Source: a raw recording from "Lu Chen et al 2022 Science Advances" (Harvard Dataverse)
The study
Six head-fixed mice were filmed with a miniscope and a behaviour camera in six sessions each: air, heat or von Frey filament to the face, with whiskers intact or trimmed off. The authors' code scores stimuli, whisking and wiping. Other mice had fibre photometry.

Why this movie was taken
It is one session of that set, apparently made to compare cortical activity and behaviour across stimuli and whisker states. Awake C57 mouse c2h1 is on a wheel, whiskers trimmed off. A hand-held 0.4 g von Frey filament (noxious) pokes the whisker pad for under 1 s every 20-30 s; stimulus times were not deposited. Synapsin-GCaMP6f reports calcium in layer 2/3 of barrel cortex, around the C2 barrel. Left: smoothed local dF/F, broad background subtracted (black = each pixel's 30th percentile, white = +9.7%); vessel outlines can come from motion or blood volume. Top right: raw fluorescence, half size. Bottom right: camera view; the tool or a fingertip may enter. 160 frames, 0.2 s each (means of 4 at 20 Hz), 117.0-149.0 s of a 35-min recording. Brain panels are rigidly motion-corrected; camera sync is approximate; whisk cycles are not resolved; pixel size unknown. The excerpt was not chosen for its content.

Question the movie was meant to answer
Does calcium activity in barrel cortex change during this session, where, and is any change related to filament contact or the mouse's movements?

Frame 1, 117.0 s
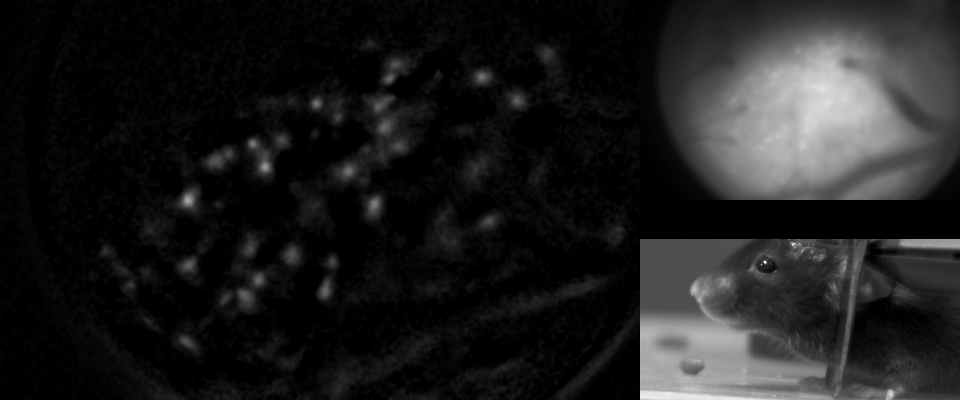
Layer 2/3 of barrel cortex is a sparse network of excitatory and inhibitory neurons, and the synapsin promoter can drive GCaMP6f in both. In the mouse, touch on the whisker pad is known to travel through trigeminal afferents, brainstem and thalamus to layer 4 and then layer 2/3, while whisking, running and arousal also change firing there. Spikes let calcium into the soma, and GCaMP6f brightens within tens to hundreds of milliseconds and fades more slowly, so each frame blends current and recent firing. With the whiskers trimmed, the filament should act mainly on skin and follicle stumps, and a 0.4 g poke may also recruit nociceptors. The test is whether activity follows contact or the mouse's own movement.

At this moment the network is already active without a visible poke: a few dozen compact, soma-sized spots stand above their own baselines, scattered across the infected area rather than gathered in one barrel-like patch. Softer patches are probably out-of-focus cells or neuropil. The mouse has its eye open and no filament touches its face, so this looks like ongoing awake activity, though an earlier movement could have left it. Faint streaks along the large vessels more likely reflect motion or blood volume than firing.

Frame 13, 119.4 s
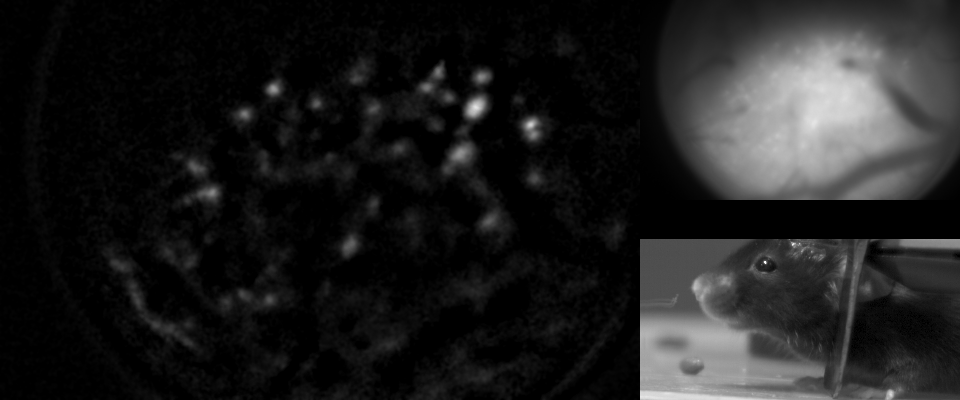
The layer 2/3 network is changing which neurons are active, and it does so before any visible touch. Many cells that were bright at the start fade over a second or two, while others take over, most strongly a loose group beside the large vessel. One of these starts to brighten near 117.8 s and is still climbing at 119.4 s; a rise lasting more than a second needs repeated spiking rather than one brief burst. Another cell, nearer the centre, rises from baseline to its peak by 118.2 s and falls by about half by 119.4 s, suggesting a brief burst. The raw fluorescence of the whole field, which the local map removes, also drifts up by 3-4% between 117.8 and 119.4 s, so a weak shared rise accompanies the turnover.

A pale object, perhaps the experimenter's fingertip, enters near 118.2 s, and by 119.4 s the filament hangs just ahead of the nose with a gap still visible. Contact therefore cannot explain these changes. Spontaneous firing is the simplest account; arousal at the approach or unresolved whisking of the stumps could contribute, though the head and face barely shift.

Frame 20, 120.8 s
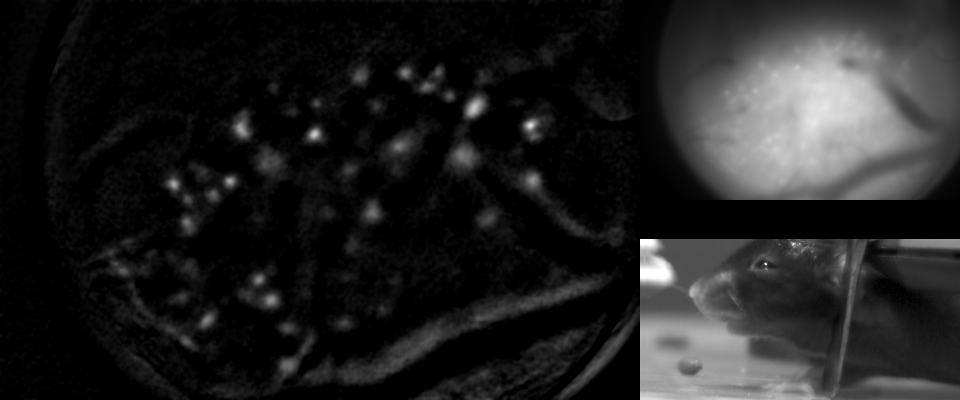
The layer 2/3 network recruits a new, scattered set of neurons around the time the filament meets the snout, and the mouse then reacts. The filament touches beneath the nose by about 119.8 s and slides back across the whisker pad, its bent tip lying on the pad by 120.2-120.4 s. Between 119.8 and 120.4 s, small groups brighten on the side of the field away from the large vessels, while the brightest cell beside the vessel slowly dims. A few of these rises begin just before apparent contact, so touch may drive some of them, but with approximate sync, ongoing turnover remains possible.

The eye begins to narrow by about 120.4 s and the body moves from 120.6 s; by 120.8 s the face, mouth and forepaw have shifted, probably a defensive reaction. The scattered cells were already bright, so that movement did not start their rises. The whole field behaves differently: its raw fluorescence is only 1-2% up during contact and reaches about 4% at 120.8 s, once the mouse moves. The sudden bands along the vessels at 120.8 s most likely come from brain displacement, which may contribute to that step.

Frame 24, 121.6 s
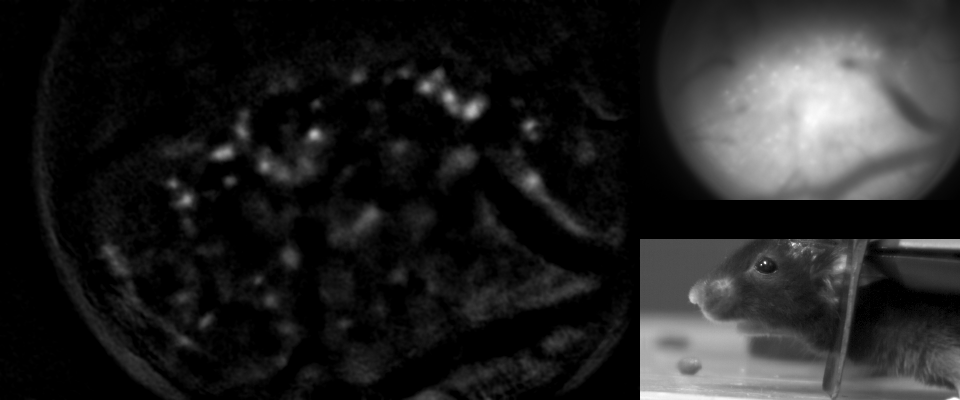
Layer 2/3 now brightens as a whole while its individual cells keep turning over. Raw fluorescence across the field, which the local map subtracts, climbs from about 4% above its pre-contact level at 120.8 s to about 9% at 121.6 s. Shared calcium in neuropil and out-of-focus cells probably accounts for much of it, though the vessel bands and field edge shift together at 121.6 s, so displacement, and possibly blood volume, may add.

On top of that rise, a compact cell on the side away from the large vessels brightens progressively from about 121.2 s, as does one in the row near the upper vessel, while the lower group and a bright cell beside the vessel fade. The gradual rises suggest renewed firing, and the fading cells are probably clearing calcium.

The filament withdraws by about 121.0-121.2 s, the narrowed eye reopens wide by 121.6 s, and the trunk and limbs change position over a wheel whose surface marks stay in place, so this is a postural reaction more than running. The field-wide rise follows the start of this reaction, which favours movement or arousal, but delayed nociceptive input fits too, and one trial cannot separate them.

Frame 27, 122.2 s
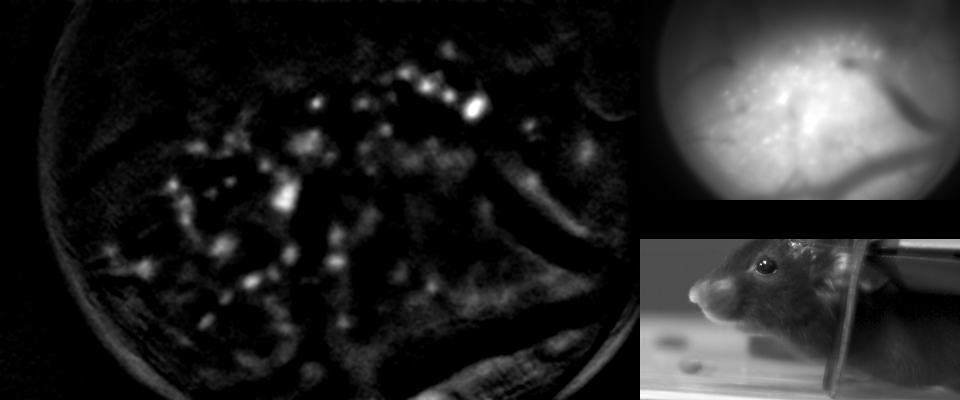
The layer 2/3 network now shifts from turnover to broad recruitment: the number of bright cells more than doubles between 121.6 and 122.2 s, and raw fluorescence of the whole field reaches about 14% above its pre-contact level on the display scale. The local map shows only the scattered part of this, because the broad part is subtracted, so it cannot say whether a barrel-sized patch also rose. From 121.8 s a large spot in the mid-field, on the side away from the large vessels, grows and becomes one of the strongest signals, while several compact cells below it and the end cell of the row beside the upper vessel also brighten.

The filament left about a second earlier, so direct touch drive is unlikely to explain these late rises. The trunk and visible limb move throughout, and by 122.2 s a pellet on the wheel surface begins to smear, so the mouse is starting to run. Movement or arousal is a better candidate, with lingering nociceptive input possible.

Many spots sharpen and vessel edges change by 122.0 s, so displacement or refocusing probably adds to the apparent recruitment. Yet from 122.0 to 122.2 s several spots keep brightening in place, and the large spot stands out in the raw image too, which favours real calcium entry.

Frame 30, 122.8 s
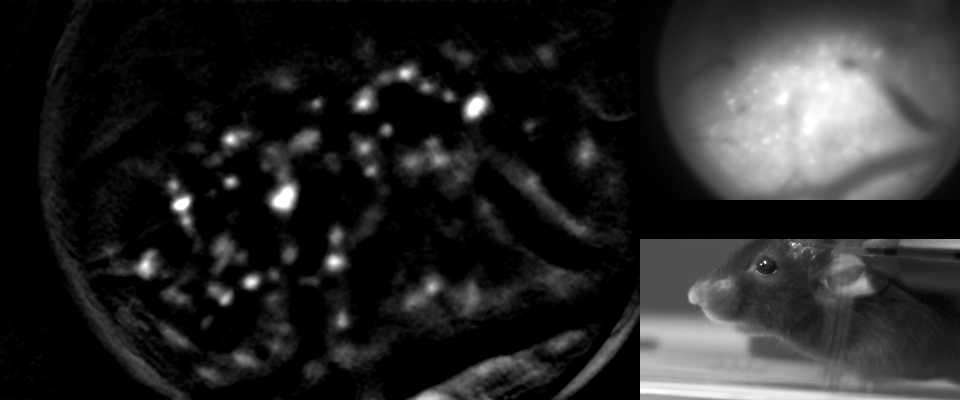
Layer 2/3 reaches its strongest activity of the response as the mouse breaks into a run. Pellets on the wheel surface streak toward the tail from 122.2-122.4 s onward, the head stays fixed, the eye stays wide and no filament touches the face. Raw fluorescence across the field peaks near 122.6 s, about 15% above its level before contact on the display scale, and it is larger away from the large vessels than beside them.

The large mid-field spot, a cell on the far side from the vessels and several compact neurons between them brighten steeply to about 122.4-122.6 s. The strongest two reach the display ceiling, so their apparent levelling-off hides any further rise. Meanwhile part of the row beside the upper vessel fades while its end cell stays at the ceiling, so firing still differs cell by cell within the shared rise.

In mouse barrel cortex, about a third of layer 2/3 neurons increase activity at running onset, and the increase lasts several seconds (PMC6565743). That fits this timing, about 1.6 s after withdrawal. Blood absorption can also change fluorescence at running onset, but calcium-insensitive GFP in visual cortex changed by only about 1% (PMC12119086), so it is unlikely to explain all of this. Lingering nociceptive drive remains possible.

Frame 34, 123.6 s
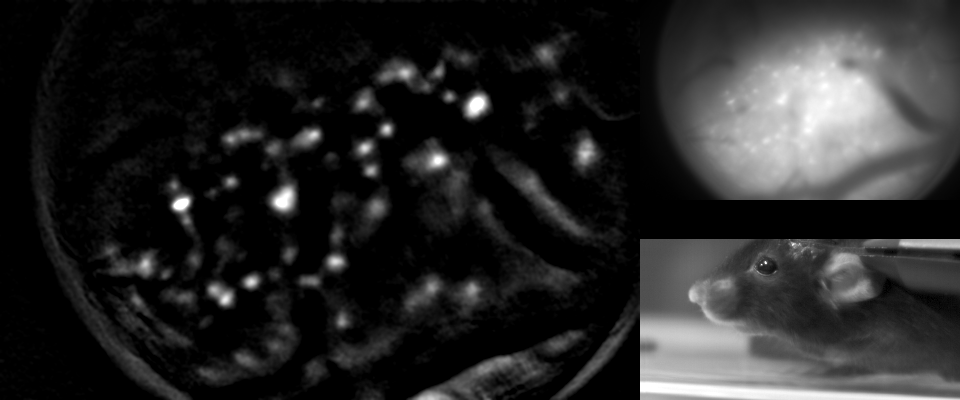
The layer 2/3 network holds its broadly active state while individual neurons swap in and out, so activity outlasts the filament's withdrawal by more than two seconds. Raw fluorescence of the whole field has started to subside but is still about 10% above its pre-contact level at 123.6 s. The large mid-field spot and the end cell of the row beside the upper vessel stay at or near the display ceiling. Sustained firing, or at least repeated spiking, is likelier than slow GCaMP6f decay alone, although clipping could hide an early decline. Between them, a close pair of cells brightens by 123.4 s, and a cell near the head of the large vessel emerges from a diffuse patch by 123.6 s. Meanwhile a cell on the far side from the vessels and several below the mid-field fade gradually, probably clearing calcium as their firing drops.

The wheel surface keeps streaking past and the visible limb changes position, so the mouse is still running. Movement or arousal could sustain the shared elevation, while the opposite changes among neighbours show that single cells do not simply follow it. A softer patch forming below the pair is less certain, since vessel outlines also change slightly.

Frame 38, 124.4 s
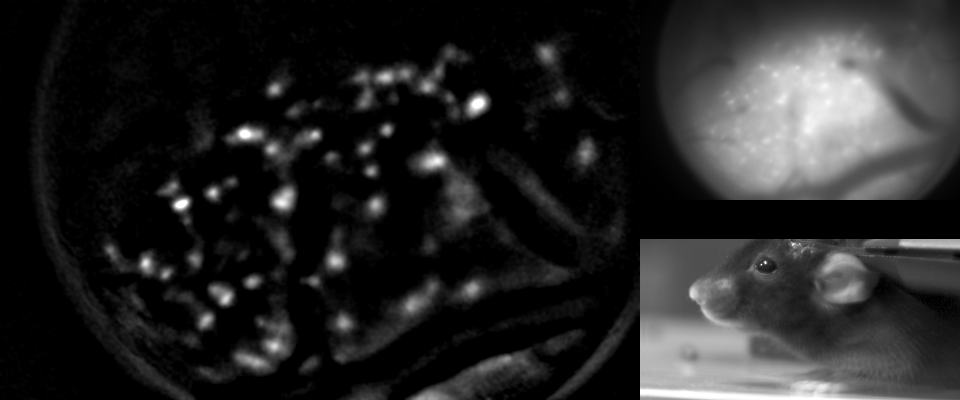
The layer 2/3 network stays active without a new poke, about three seconds after the filament left, but the firing is moving to other neurons while the field-wide fluorescence keeps falling, to about 7% above its pre-contact level. The mid-field spot leaves the display ceiling and dims by 124.2-124.4 s, as do cells of the close pair, probably clearing calcium as spiking drops. Meanwhile a cell at the far edge from the lower vessel emerges by 124.0 s, and a neighbour farther from the large vessels brightens into one of the strongest signals. Their progressive rise over several frames favours renewed firing.

The soft patch below the pair condenses into a compact spot, so it probably holds a real cell brought into sharper focus. The broad glow growing beside the large vessel could be neuropil, but nearby vessel bands change at 124.4 s, so displacement or blood volume is as likely.

The wheel surface, which had streaked in nearly every frame, holds still between 124.2 and 124.4 s while the forepaw reappears. The run is ending in a few last steps, and the shared fluorescence is declining with it, although the turnover among cells has no clear tie to single steps.

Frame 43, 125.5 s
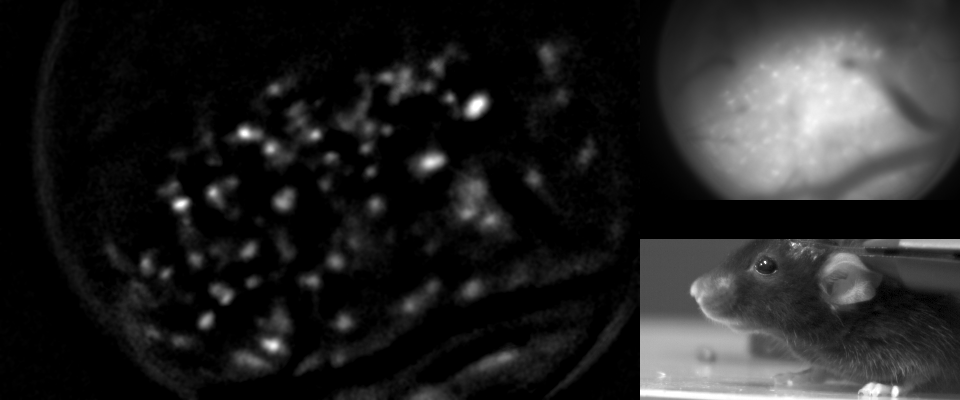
The layer 2/3 network is now quieting unevenly: more neurons fade than brighten, about four seconds after the filament left. From about 124.8 s, many compact cells in the mid-field and on the side away from the large vessels dim gradually, as expected when spiking drops and calcium is cleared. The end cell of the upper row stays strong, and the cell near the head of the large vessel peaks around 124.8-125.1 s before easing slightly, so both probably kept firing.

The mouse brings its forepaw back and reshapes its trunk through about 125.1 s, then holds nearly the same posture with the eye wide. The decline overlaps this movement, so stopping did not simply trigger it; waning arousal or ordinary turnover could also contribute.

Two small spots emerge at the edge of the glow beside the large vessel by 125.5 s, possibly cells. Yet the adjoining vessel band fades and the upper row smears, so displacement or refocusing may explain these and some of the dimming.

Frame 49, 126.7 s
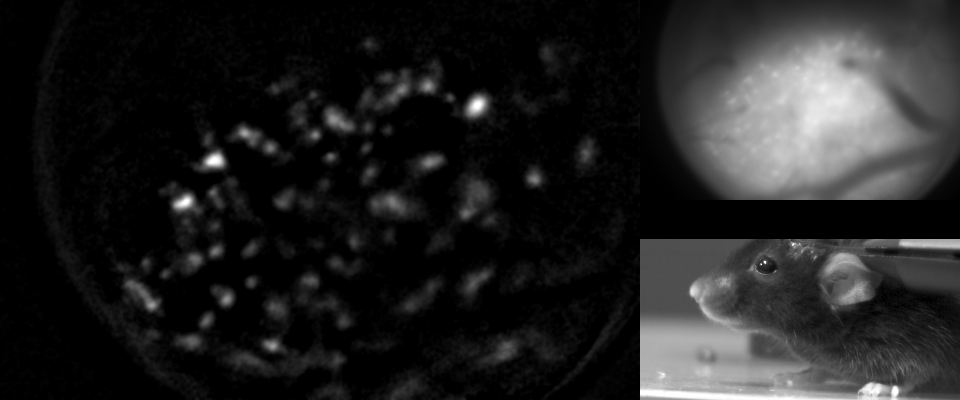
The layer 2/3 network keeps quieting, but single neurons can still switch on strongly while the mouse is still and untouched, about five seconds after the filament left. One compact cell on the side away from the large vessels emerges from near baseline at 125.7 s and climbs to one of the strongest signals by 126.3-126.5 s. That stepwise rise, while its neighbours hold or fade, suggests a sustained burst. Meanwhile the cell near the head of the large vessel and a pair in the mid-field dim, probably clearing calcium, whereas the end cell of the upper row stays bright and is probably still spiking.

The eye stays wide and the posture barely changes, so neither contact nor visible movement explains this recruitment. Spontaneous firing is the simplest account, with unresolved stump whisking or arousal possible.

A soft patch spreads in mid-field from 126.1 s, but vessel bands weaken at the same time, so refocusing or blood volume may contribute. The two small spots beside the large vessel blur back into the glow, which weakens my suggestion that they were cells.

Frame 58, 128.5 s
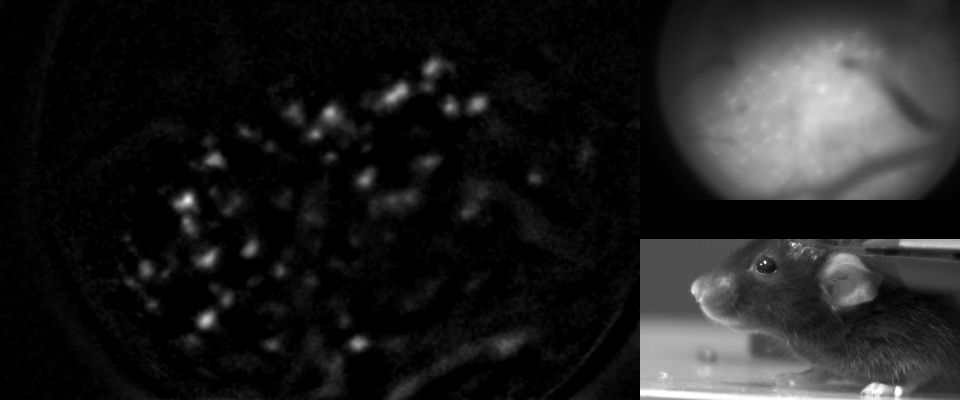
The layer 2/3 network keeps thinning out while handing its firing to new neurons, six to seven seconds after the filament left. The end cell of the upper row, bright for several seconds, now dims steadily, as do the strongest compact cells on the side away from the large vessels and the soft mid-field patches. Their gradual loss fits calcium clearance after spiking slows.

Replacements switch on at different times. One compact cell in the lower part of that side rises from 127.1 to 127.5 s and then eases, suggesting a short burst. By 127.9 s several more emerge, including the end cell's immediate neighbour, and most stay visible through 128.5 s, so they probably keep spiking. The lower vessel's outline strengthens at the same time, so refocusing may sharpen some of them.

The mouse stays untouched, its eye wide and posture nearly fixed; a slight snout shift could be sniffing. This favours ongoing spontaneous turnover over contact or stepping.

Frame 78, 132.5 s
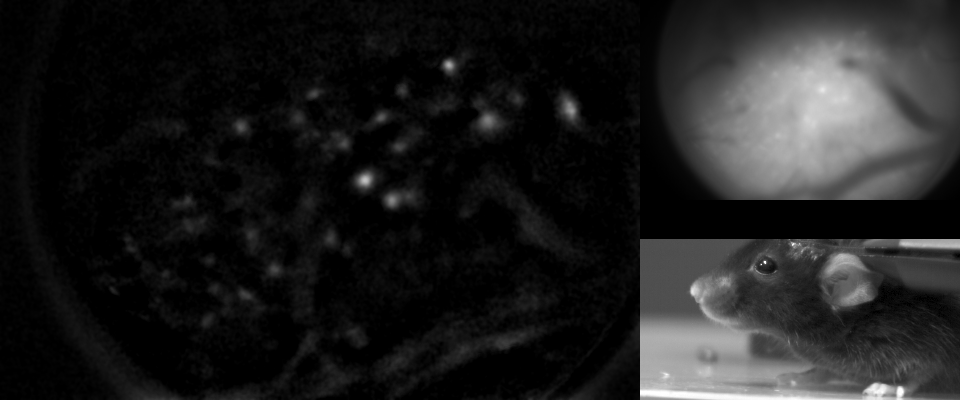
The layer 2/3 network falls to its quietest state so far, about 11 seconds after the filament left, while a few neurons toward the large vessels fire strongly. On the side away from those vessels, most compact cells dim progressively from 129.1 s and are faint by 132.5 s. Raw fluorescence of the whole field sinks too, to about 7% below its level before contact, so the quieting is shared and not only a loss of single cells. This multi-second decline is slower than GCaMP6f's decay after a single burst, so firing is probably tapering off; blood volume could add to the broad part.

Against that decline, a mid-field neuron that was fading until 129.9 s flares between 130.5 and 131.1 s and stays bright, probably through repeated spiking. A neighbour follows by 132.5 s, and another cell beyond the upper row appears by 131.1 s and persists. Others light up only briefly.

The mouse holds its body still, eye wide and face untouched. A slight snout shift at about 130.3-131.1 s overlaps the first flare, so sniffing or stump whisking could contribute. Falling arousal could explain the general quieting, but this is a guess. Vessel bands and the field edge also strengthen, so refocusing or displacement may add to the dimming.

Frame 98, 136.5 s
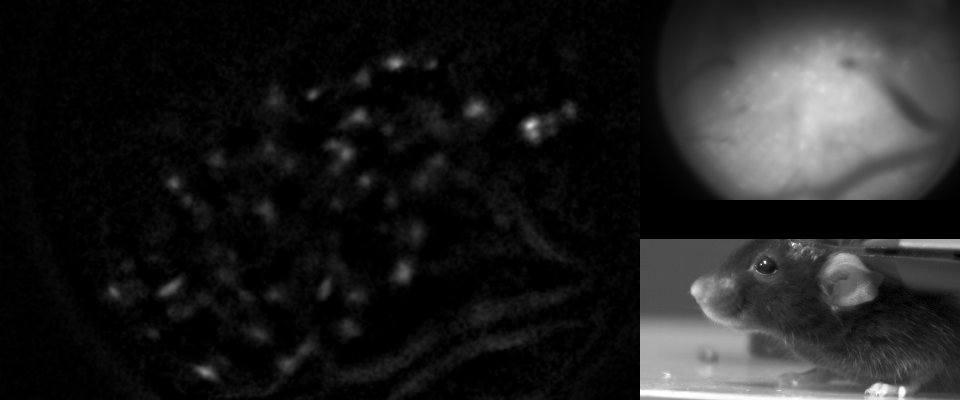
The layer 2/3 network rebounds from its quiet spell without a touch, and a small face movement comes first. The snout and whisker pad shift between 133.9 and 134.5 s while the trunk and forepaws stay in place, probably sniffing or whisking of the stumps. Raw fluorescence of the whole field climbs 6-7% between 133.7 and 134.7 s, and by 135.1 s cells are bright on both sides of the field, about 13-14 seconds after the filament left. Both fall back by about 136 s. A tight cluster beyond the upper row brightens from 134.1 s and stays bright while its previously active neighbour fades, which favours cell-specific firing. Other cells, including one on the side away from the large vessels, peak near 135.1 s and then ease, suggesting shorter bursts. The mid-field pair that flared earlier dims gradually, probably clearing calcium.

The eye stays wide and the face untouched, so contact is excluded, but the face movement means this rebound is not clearly movement-free. Whisking, sniffing or an arousal change that drives both is likeliest. The field edge and vessel bands also weaken by 134.5 s, so refocusing or displacement probably exaggerates the rebound. The new sliver-shaped spots are particularly doubtful as cells.

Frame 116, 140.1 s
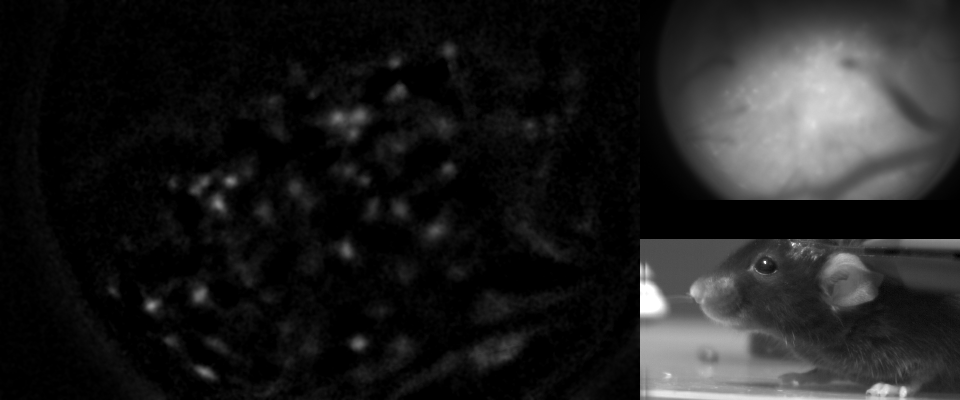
The layer 2/3 network fires a second, sharper wave while the mouse is untouched, then starts another round of turnover as the next poke arrives. From 136.7 s, neurons on the side away from the large vessels and near the upper row brighten together, and they peak between about 136.9 and 137.7 s. The raw fluorescence of the whole field rises by about 4% between 136.1 and 137.1 s, so the wave is partly shared. Only slight snout movement precedes it, near 136 s. Most cells fade by 138.9 s, as expected if a brief burst ends and GCaMP6f's calcium signal decays. The tight cluster beyond the upper row dims as they rise, which argues against a uniform gain. A solitary mid-field cell lights up at 138.3 s and stays bright to 139.5 s, so it probably keeps spiking.

The fingertip enters at about 139.3 s, as a far-side cluster is rebrightening. By 140.1 s the filament reaches or nearly reaches the snout, and a compact group in the upper mid-field has newly appeared. Touch could drive this group, but similar recruitment occurred without touch, and the broad fluorescence stays flat. The eye and posture show no reaction yet. Vessel bands change through the interval, so the chain-like arc at 137.1 s may partly reflect displacement.

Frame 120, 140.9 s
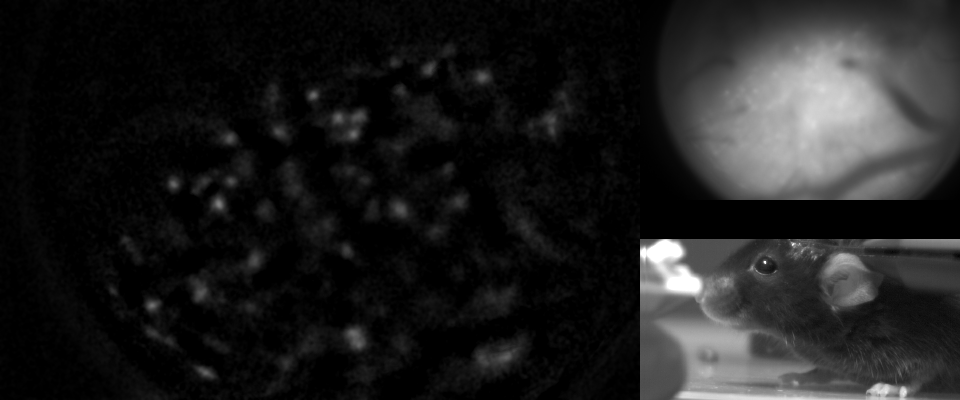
The layer 2/3 network responds to the press, if at all, with a modest, dispersed recruitment. The filament spans to the snout at 140.1-140.3 s, and by 140.5-140.7 s the fingertips reach the snout, so the filament is probably bent against the skin, or a fingertip may be touching it. Raw fluorescence of the whole field stays within about 1% of its level before contact, and the number of bright cells does not rise. Nearly a second of apparent contact therefore produces no measurable field-wide calcium rise.

A mid-field cell brightens by 140.5 s and holds. Between 140.7 and 140.9 s, several compact cells emerge along the upper margin, some toward the large vessels, and another strengthens at the edge of the far-side cluster. Their timing fits touch or nociceptive input, but untouched periods produced similar recruitment. Meanwhile the upper mid-field group dims slightly despite continuing apparent contact, so it is not tracking pressure in a sustained way.

The eye stays wide and the posture steady, so no visible defensive movement explains the new cells, although covert arousal could. Streaks lengthen at the field edge and the lower vessel band fades, so slight displacement may sharpen some spots.

